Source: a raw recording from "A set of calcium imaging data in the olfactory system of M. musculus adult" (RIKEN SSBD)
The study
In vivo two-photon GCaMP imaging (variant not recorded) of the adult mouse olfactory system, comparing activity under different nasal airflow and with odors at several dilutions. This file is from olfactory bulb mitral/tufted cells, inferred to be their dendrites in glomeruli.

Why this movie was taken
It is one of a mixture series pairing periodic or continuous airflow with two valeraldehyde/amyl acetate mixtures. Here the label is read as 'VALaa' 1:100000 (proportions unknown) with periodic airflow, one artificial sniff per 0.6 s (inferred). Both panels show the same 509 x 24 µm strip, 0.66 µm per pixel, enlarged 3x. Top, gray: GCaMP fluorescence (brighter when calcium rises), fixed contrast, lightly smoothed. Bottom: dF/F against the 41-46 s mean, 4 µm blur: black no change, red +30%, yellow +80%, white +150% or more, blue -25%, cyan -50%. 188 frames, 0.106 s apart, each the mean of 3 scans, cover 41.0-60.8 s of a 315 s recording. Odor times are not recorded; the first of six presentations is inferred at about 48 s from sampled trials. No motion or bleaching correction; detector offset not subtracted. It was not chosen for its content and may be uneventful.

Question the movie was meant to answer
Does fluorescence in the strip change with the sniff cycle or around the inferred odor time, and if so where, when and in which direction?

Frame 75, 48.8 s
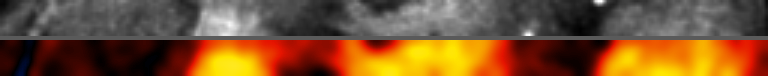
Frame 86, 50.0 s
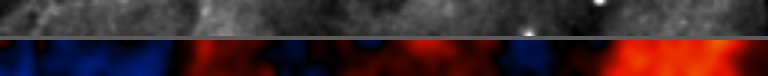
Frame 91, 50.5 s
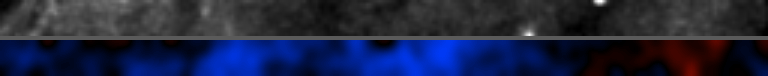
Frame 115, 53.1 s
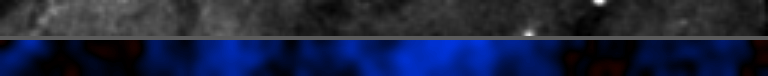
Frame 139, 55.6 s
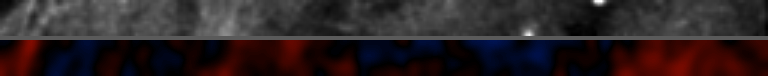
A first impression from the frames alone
The post-odor calcium undershoot follows airflow sensitivity, not the size of the odor response. In the frames, the right region has the largest odor peak (about 140%) and the longest-lasting calcium, yet it goes back to crests of 15-17% at 51.5 and 52.1 s and later averages only about 2% low. The left-centre and middle regions peak lower (about 120 and 105%) but then sit 10-12% below their pre-odor mean and stay about 6-8% low to the end. These two also have the largest clean-air swing (about 15% either way, against 10% on the right). Self-inhibition or depletion that grew with activation should have hit the right region hardest. Inference: the undershoot may be a loss of tonic airflow-driven input, from receptor adaptation or presynaptic inhibition of sensory axons, so that it shows only where that input is large. Slow residual calcium on the right could instead hide an equal undershoot. Three regions cannot establish a correlation.

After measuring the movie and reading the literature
Post-odor calcium dip in three bulb regions
After a brief odor, three responding patches of one mouse's olfactory bulb end up about 3-7% below their starting brightness in all four recordings, including the patch that first seemed spared, but in one recording most of that dip is shared by a patch that barely answered the odor, and the cause is untested.

Three tests first. The deciding one, regressing dip depth on airflow swing and odor response across many glomeruli and animals, cannot be run: four movies show one strip, one odor event each. A drift test came out inconclusive: when each region's 7 s pre-odor slope is extrapolated, only 1 of 12 region-movies still dips by more than 2 SE. A reference test was passed in 10 of 12.

Mitral and tufted cells show ongoing calcium in clean air, partly driven by airflow. The first reader saw two regions stay low after an odor while the third, with the largest response, seemed to recover, and proposed that the dip follows airflow sensitivity. The numbers are real: peaks of 116, 112 and 140%, airflow amplitudes of 14.5, 14.5 and 10.3%, and late means of -6.1, -7.5 and -2.6%.

The proposal is not supported, although it is not excluded. The right region ends below baseline in 4 of 4 movies, and below the far-left reference in 3 of 4. A decaying tail explains its delay well in 3 of 4 movies and barely in movie 37. The late difference from the other regions is clear in the main movie and reaches about 2 SE in one comparison of six elsewhere. Nor is the right response the largest in most movies. Far-left tissue with matched airflow swing does not dip in the two continuous-flow movies, which suggests odor activation is needed. In the two pulsed movies 5 of 7 and 4 of 7 far-left blocks do dip, which speaks against that.

Other results favor the reader. Dip and swing correlate in all four movies, and early regression weights favor swing. But swing and odor response correlate at 0.77, and weights reverse when the right region is left out.

Processing matters. Averaging three scans and a 4 µm blur cannot create a 10 s dip. The short excerpt, 41-46 s baseline and lack of bleaching correction could contribute drift, most clearly in movie 38. The unsubtracted offset changes sizes: gray values give dips about twice as large, and in movie 39 rank the right region deepest. Depth comparisons between regions are therefore unsafe. Focus change was not testable.

Seen: low fluorescence after the odor in three regions. Untested: the cause. Lost tonic excitation is plausible, since suppressed output can accompany below-baseline glutamate (PMC8059884), the nearest work opened. What may be new is only the roughly 10 s duration after a strong response. The likely source paper could not be read.

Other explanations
Not mutually exclusive, so these do not sum to 1.
1) Depth follows airflow swing, not odor response (reader). About 15%. For: dip-swing correlation among responding blocks -0.63 to -0.91 in 4 of 4 movies; regression weight for swing exceeds that for odor early in 4 of 4 and late in the 2 pulsed movies; crests fall more than troughs (main L 13.6 to 6.0, -15.6 to -19.8). Against: late odor weight is larger in both continuous movies; late correlation with odor peak there is -0.93 and -0.92; weights swap when R is left out; swing and odor response correlate at 0.77.
2) Depth needs odor activation and scales with tonic drive. About 30%. Late R/M ratios 0.5-0.9 loosely match the swing ratio 0.7, but shared dilution by offset or neuropil would do the same.
3) Slow drift, bleaching or focus. About 15% as the whole cause, more as a part, especially in movie 38 (far-left -2.2, CI -2.8 to -0.5). Against: the change is step-like across the odor in L and M (-3.6 to -8.0% in 8 of 8), though far-left also steps -3.6 in movie 38 and R only -0.9 to -3.9.
4) Hemodynamic absorption in active regions. About 10%; no reference channel.
5) Indicator or calcium-extrusion kinetics. About 5%; variant unknown, untested.

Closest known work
PMC8059884 (opened, passages), nearest: suppressed mitral/tufted output often came with glutamate below baseline, attributed to possible input adaptation, receptor inhibition or loss of tufted-cell drive. Same: suppression as lost ongoing excitation. Differs: measured from odor onset to 0.5 s after offset.
PMC8474650 (opened): 438/500 output glomerulus measurements responded and returned to baseline; 2/500 had an off increase then suppression. Differs: no multi-second dip after an on response in the passages read.
PMC4585128 (opened, passages): responses reduced for minutes after 30 s odor, attributed to peripheral adaptation. Differs: response size, not baseline.
PMC3610170, PMC6597857, PMC5179112 (opened, passages): no match found.
Left as new: at most a roughly 10 s baseline dip after a strong brief odor response, with an early lag in one of three regions, under both flows.

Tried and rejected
- Regression of dip on swing and odor response: unstable; main-movie late weights -1.8/-0.4 become -0.15/-2.3 without R. Blocks within a glomerulus are not independent, so no p value.
- Exponential fits for L and M are poorly constrained (tau hit its bound for L in 38 and 39).
- Decay-time comparison did not separate R consistently (20% decay 0.42-0.64 s vs 0.42-0.53 s).
- Slope extrapolation is too noisy (SE 2-4%).
- Sham halves of the pre-odor period differ by -1.6 to +1.5% across movies.
Not runnable: presentations 2-6 (outside the clips), more animals, sensory axon or glutamate imaging, offset subtraction, a hemodynamic channel.

